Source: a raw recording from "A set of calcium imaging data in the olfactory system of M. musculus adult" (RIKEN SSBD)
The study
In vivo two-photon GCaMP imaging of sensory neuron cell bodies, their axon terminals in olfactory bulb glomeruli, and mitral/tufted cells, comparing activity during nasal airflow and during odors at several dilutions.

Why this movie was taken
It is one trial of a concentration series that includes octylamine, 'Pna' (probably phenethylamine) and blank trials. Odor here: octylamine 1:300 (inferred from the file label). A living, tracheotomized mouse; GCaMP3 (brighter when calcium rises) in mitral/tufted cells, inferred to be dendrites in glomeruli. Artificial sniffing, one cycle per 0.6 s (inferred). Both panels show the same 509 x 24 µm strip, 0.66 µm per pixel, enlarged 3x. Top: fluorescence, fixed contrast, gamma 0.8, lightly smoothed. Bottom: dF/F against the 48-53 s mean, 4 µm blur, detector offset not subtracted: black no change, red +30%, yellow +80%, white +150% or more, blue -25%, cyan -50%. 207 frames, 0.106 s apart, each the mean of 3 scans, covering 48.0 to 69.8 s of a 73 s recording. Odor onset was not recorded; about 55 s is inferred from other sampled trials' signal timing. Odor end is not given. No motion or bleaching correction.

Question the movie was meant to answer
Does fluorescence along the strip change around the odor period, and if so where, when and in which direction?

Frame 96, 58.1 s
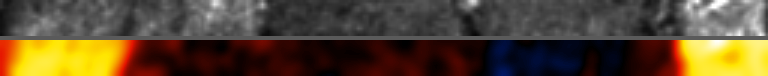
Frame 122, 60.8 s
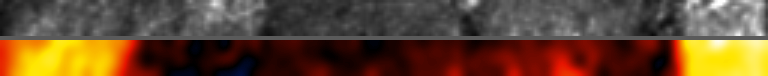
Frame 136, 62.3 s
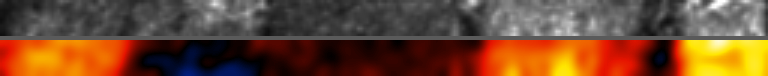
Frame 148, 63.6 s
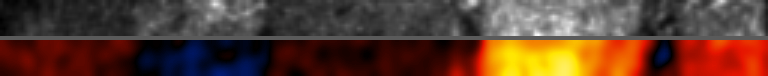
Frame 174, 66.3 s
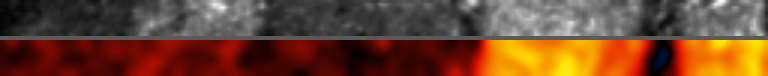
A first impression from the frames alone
A glomerulus turns on strongly about 4.5 s after its neighbors, while the odor response is still running. Seen: the wide tuft sits slightly below its mean until about 59 s, starts rising near 59.8 s and reaches about +78% by 63.6 s. The end glomeruli switched on at 55.3 s and fell only after 62.0 s, so this did not start as an off response. The earlier summary reports a weaker, later version in the dilute octylamine trial and immediate responses to phenethylamine, so the tuft can respond fast. Inference: octylamine may first suppress this channel, either through interneurons or by antagonism at the receptor, and suppression then loses to excitation. Slow ligand access, conversion of the amine in mucus or a contaminant in the odor line would also give a delay.

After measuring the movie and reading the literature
A smell input unit that switches on late
In one recording from one mouse given octylamine, one patch of the smell-processing brain stayed quiet for about four seconds while its neighbors fired, then brightened strongly and stayed bright after their first response had fallen; the cause is untested, and a second, weaker dose gave only an uncertain repeat.

What is missing comes first: no same-dilution repeat, odor trace, axon imaging or blocker exists in these files, so the cause is untested, and the strong event was seen in 1 of 2 octylamine movies from one mouse.

Mitral and tufted cells send tufted dendrites into glomeruli, each fed by one receptor type. With octylamine 1:300 the two end glomeruli brightened within the second after 55.1 s. The wide tuft stayed at -3%, broke upward at 59.3 s (60.1 s with a longer fit window; sustained crossings 59.4-60.3 s), reached +124% at 65 s and was still about +84% at the end. Borders are sharp, the adjacent gap is flat, shifts are at most half a displayed pixel, and the tuft is not clipped. Three-scan averaging and my 0.6-s smoothing blur onset by tenths of a second, not four seconds. The unsubtracted or altered offset changes percentages, not timing. The excerpt starts at 48 s and ends at 69.8 s, so earlier states and the eventual decay are unseen.

Phenethylamine drove the tuft at once in 2 of 2 movies (+74%, +87%), and the blank had no rise after 57 s. Several results speak against a stronger reading. The dilute octylamine rise, 10.2 units in 4 s, matches a spontaneous 10.7-unit rise in the blank, and its onset is 60.2 to 64.5 s depending on method, so it does not clearly precede its neighbors' fall at 61.9 s. The other glomeruli re-rise at about 62 s in that trial too. The blank tuft baseline is twice as bright. In the main trial only 27% of the rise was done by 61 s, and the neighbors already changed at 60.4-60.8 s.

Thus 'not an off response at its start' holds in 1 of 2 octylamine movies, if odor lasted as long as the neighbors' responses (inference). 'Suppression loses to excitation' is poorly supported: suppression is -3% where the rise is largest and -15% where it is smaller, on a trace already drifting down.

Best account, about 50%: a slow, late response to octylamine growing around odor end. A spontaneous state change is the main rival, about 20%.

The nearest opened paper, Adam et al. 2014, reports seconds-late, slow and off responses in mitral cells. What remains is one tuft that was immediate for one amine and late for another. The probable source, Iwata et al. 2017, could not be read and may plot this trial.

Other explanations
(a) Spontaneous tuft state change: about 20%. For: in the blank the tuft rose by 10.7 units in 4 s from about 55 s and its baseline is 45 units against 21.5, close to the late peak of 48; the dilute rise is no bigger. Against: main rise over twice as large, flat before odor; the blank field is shifted by about 4 displayed pixels with correlation 0.66, so baselines are not strictly comparable. (b) Delayed recruitment during odor, unrelated to its end: about 13%. For: onset precedes the phenethylamine fall (60.4-61.0 s) and the octylamine fall (62.4 s). Against: 73% of the main rise and 91% of the dilute one came after 61 s. (c) Suppression then escape or rebound: about 10%. For: -15% in the dilute trial. Against: only -3% where the rise is largest; the dilute trace was already -5% before odor. (d) Contaminant or metabolite: about 5%, untested; carry-over of phenethylamine is unlikely if file number is run order (inference). (e) Motion, focus or spread: under 2%. (f) Depolarization block relieved as odor falls: unlikely; it predicts an early transient, and only a stripe at x 585-600 shows one (about +20%).

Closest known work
Nearest: PMC4219419 (Adam et al. 2014; passages opened): two-photon imaging of mitral, tufted and glomerular cells with 15 s odors. Mitral latencies usually 0.5-2 s 'or even later during the stimulus', slow rises, persistent increases, occasional off responses; tufted cells fast, with no off responses. Same: seconds-late mitral excitation. Left as new: a whole glomerular tuft doing so, immediate for one amine and late for another, in one mouse and one strong trial. PMC8059884 (opened): glutamate input to mitral/tufted dendrites shows facilitating, adapting, suppressive and biphasic courses, closely tracked by calcium; no seconds-late onset seen in the passages read. PMC9352350 (opened): amine glomeruli, including phenethylamine/TAAR4; maps, not late onset in the passages read. PMC7335155 (opened): receptor antagonism in mixtures. PMC6768483 (opened): odor- and region-dependent response speed of sensory glomeruli. PMC5579037 (abstract only): odorant conversion by an olfactory enzyme modifies receptor responses; relevant to a rival.

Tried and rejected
Motion or focus change: shifts of at most 0.5 displayed pixel, patterns stable. Repeated frames: none. Clipping: none in the tuft, 0.3% in the right glomerulus. Light spread: the dark gap does not follow, and the right glomerulus fell while the tuft rose. Spatial correlation as proof of same dendrites: weak, because baseline brightness also correlates. The dilute trial as a clean repeat: rejected on size and onset. Searches for odor afterimage, off responses and mucus metabolism gave no octylamine late-onset report.

